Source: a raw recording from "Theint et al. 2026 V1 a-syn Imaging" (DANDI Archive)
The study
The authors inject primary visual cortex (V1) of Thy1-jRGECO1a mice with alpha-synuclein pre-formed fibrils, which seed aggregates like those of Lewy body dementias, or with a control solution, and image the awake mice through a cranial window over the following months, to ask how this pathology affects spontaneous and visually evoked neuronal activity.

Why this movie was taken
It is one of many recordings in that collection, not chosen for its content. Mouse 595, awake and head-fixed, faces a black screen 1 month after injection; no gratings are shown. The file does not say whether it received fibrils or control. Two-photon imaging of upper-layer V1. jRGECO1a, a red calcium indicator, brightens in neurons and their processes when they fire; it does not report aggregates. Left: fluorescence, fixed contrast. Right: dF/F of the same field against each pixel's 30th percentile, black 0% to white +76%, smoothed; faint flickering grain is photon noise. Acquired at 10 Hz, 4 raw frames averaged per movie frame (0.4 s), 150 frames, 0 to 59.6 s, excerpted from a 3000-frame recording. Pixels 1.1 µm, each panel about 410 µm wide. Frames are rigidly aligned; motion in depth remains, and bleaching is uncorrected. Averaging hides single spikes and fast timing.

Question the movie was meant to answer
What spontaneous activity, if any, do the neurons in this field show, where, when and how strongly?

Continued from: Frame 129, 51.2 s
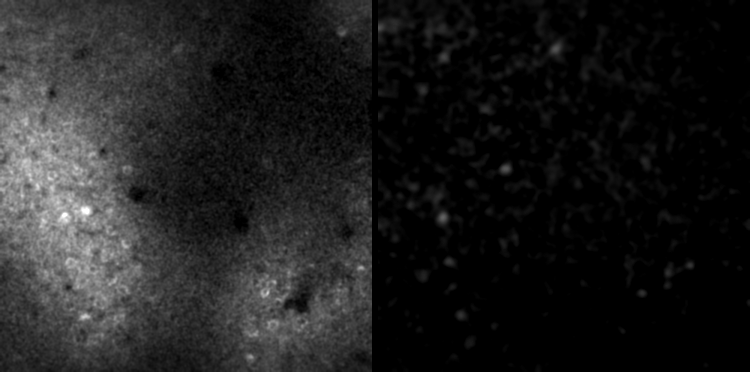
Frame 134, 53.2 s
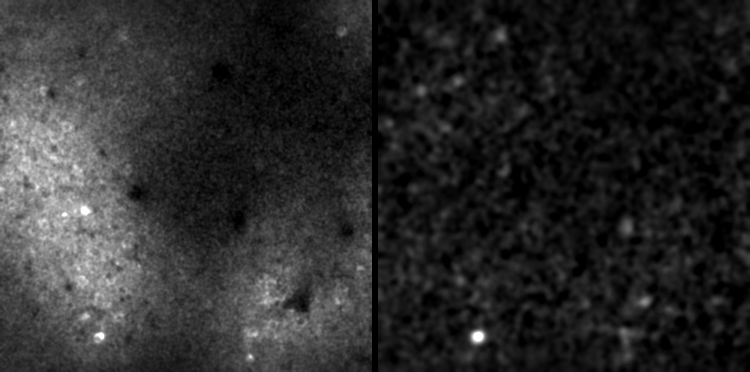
The network emerges from its lull through staggered bursts in single neurons. The filled soma on the outer side of the steadily bright one, the same cell that fired from 0.8 to 2.4 s, is modest at 51.2 to 51.6 s, peaks at 52.0 s, is moderate at 52.4 s and leaves a trace at 52.8 s. Its build-up and fall are consistent with a short spike train and calcium clearance. The inner-border ring stays raised through 52.4 s, so two of the weak spots I doubted at 51.2 s were probably real activity.

A soma above the larger region peaks at 52.4 s, then fades. A low soma in that region, faint to moderate at 52.4 s, becomes by far the strongest at 52.8 s, at nearly twice its baseline, and holds that level at 53.2 s, so it probably keeps firing.

The neuropil recovers from below baseline at 51.6 s to a diffuse lift by 52.8 s while rings blur. Depth movement or shared background input could produce this and makes weak spots around the gap doubtful, but neither can easily explain the compact low burst.

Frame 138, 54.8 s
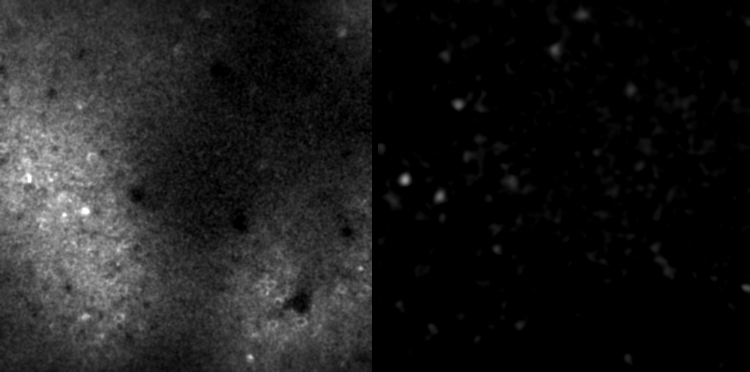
The network recruits a cluster of neurons across the larger glowing region, then abruptly loses most of that activity. The low soma stays strong until 54.0 s and is much weaker by 54.4 s; more than a second at that level supports the earlier reading of continued or repeated firing. At 53.6 s the filled soma beside the steadily bright one fires again and stays raised through 54.4 s; the upper gap-side neuron rises with it but is near quiet by 54.0 s.

By 54.0 s at least six somata in the middle and upper larger region are raised together. A ring at its inner side and a cell at the field's edge are strongest and stay high at 54.4 s, while two adjoining cells at the lower inner border, below the ring active at 52.4 s, strengthen. Cells around the gap do not join, so local recurrent input or region-specific drive probably recruits this group, though chance overlap remains possible.

By 54.8 s only two somata there remain clearly raised, one of them new, and the inner-side ring persists only faintly. A loss this fast is expected once firing stops, given the indicator's reported half-decay of 0.11 to 0.18 s in V1 of Thy1-jRGECO1a lines (PMC6181368). Neuropil falls first in lower tissue, then everywhere, so reduced background input or depth movement may deepen the silence and makes weak rises doubtful.

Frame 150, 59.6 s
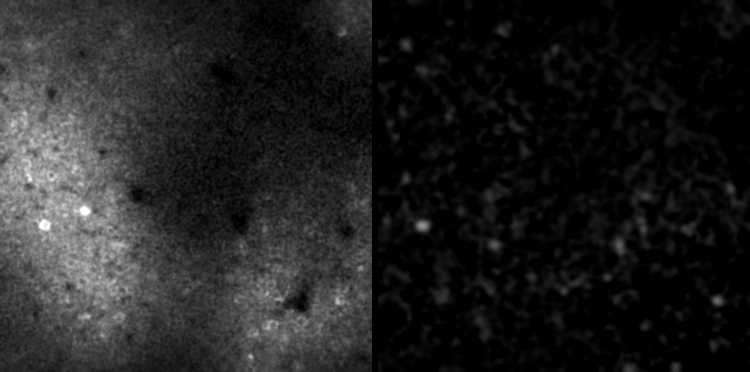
The network keeps passing short firing bouts between small groups of neurons, with some cells recruited again. By 55.6 s a low soma in the larger region and a neuron below the dark gap burst together. By 56.4 s both are weak, and an outer-edge soma in the larger region, already moderate at 56.0 s, becomes the strongest cell at nearly twice its baseline, joined by another soma and more weakly by a ring at the lower inner border. The outer-edge soma and the other soma fade by 57.2 s.

At 57.6 s firing moves below the gap, where a short chain of cells runs down to the field's lower edge, and to a cell toward the side edge; the lowest stays strong at 58.0 s. The outer-edge soma fires again at 58.0 s, this time with a compact body adjoining the inner-border ring rather than with the ring itself, so the pairing is not cleanly repeated. The low soma returns at 58.8 s.

At 59.6 s a soma further out from the steadily bright one, which was also active at 10.0 s, is modestly raised, and the compact inner-border body only weakly.

The neuropil lifts modestly at 57.6 to 58.0 s, through background input or slight depth movement. Across the minute, compact somatic bursts support sparse, staggered firing more firmly than network-wide synchrony; with treatment unknown, they cannot be linked to pathology.

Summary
Layer 2/3 neurons, probably mostly pyramidal cells, sit in a felt of axons and dendrites. When they fire, calcium entry brightens jRGECO1a; pumps and buffers then clear it, with a half-decay reported at 0.11 to 0.18 s in V1 of Thy1-jRGECO1a lines (PMC6181368), so signals held for a second mean continued firing. With no gratings shown, this network fired in brief, staggered bouts that passed between small groups. Two neighbours beside the dark gap burst together at 7.6 to 8.0 s, and two low somata in the larger glowing region dominated at 12.0 s. The lower gap-side neuron fired alone and hard at 19.2 to 19.6 s; the upper burst at 24.8 to 25.2, 30.0 and 38.0 to 38.8 s. Cells below the gap peaked at 31.2, 41.2 and 48.0 s. A low soma stayed strong from 52.8 to 54.0 s, when at least six somata higher in that region rose together. Near-silence came at 18.4 and 44.4 to 47.2 s. The diffuse signal swung by up to about 16% across the whole field, usually with little change in fine texture, so shared background input and slight depth movement cannot be separated. Depth movement is likeliest at 14 to 20 s and 45.2 to 46.4 s, when the steadily bright soma also dimmed. Modest firing continued at 59.6 s.

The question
The movie answers this in large part. Neurons show spontaneous activity: sparse somatic bouts, mostly lasting 0.4 to 0.8 s and at longest about 2 s, throughout the minute, in the larger glowing region, around the gap and occasionally in sparse tissue. The strongest roughly double a cell's signal and exceed the 76% display range; most others are weaker. The clearest frames are 8.0, 12.0, 15.6, 19.6, 24.8, 31.2, 38.4, 41.2, 43.2, 48.0 and 52.8 to 54.0 s. Several cells sometimes rise together (0.0, 21.2, 48.0, 54.0 s), but among 71 cell-sized active spots no frame had more than six clearly active, no more than shifting each cell's trace at random in time produces. So the data show no network-wide synchrony, although single groups could still share input. Weak spots and apparent silence remain uncertain, and spike counts cannot be recovered. Nothing can be attributed to alpha-synuclein, because treatment is unknown.

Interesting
First, one filled soma in the larger region stays bright with little dF/F. In other work jRGECO1a accumulates in lysosomes as bright material that does not respond to calcium (PMC4846379), also in Thy1-jRGECO1a mice, where nuclear filling was not seen (PMC6181368). Such build-up is therefore a leading guess, with chronically raised calcium or ill health as alternatives. Its lack of transients is clear, the cause unknown. A depth stack, a calcium-insensitive marker and later staining for lysosomes and phosphorylated alpha-synuclein would help.

Second, the upper gap-side neuron and a soma in the sparse middle burst in the same frame at 30.0 s, with a faint line between them. They look like two cells, because the sparse-middle soma fired at 35.6 and 50.4 s without the other. One coincidence cannot show a connection; the full 3000 frames, compared with time-shuffled traces, could test it.

Third, a thin process brightened with the lower gap-side neuron at 8.0 to 9.2 and 10.8 to 11.2 s. It is probably that cell's dendrite, carrying calcium from back-propagating spikes or synaptic input, with moderate confidence: its signal follows this cell (correlation about 0.4) far better than the neighbour just above. Faster imaging of the sparsely labelled cell, with simultaneous electrical recording, could separate these sources.

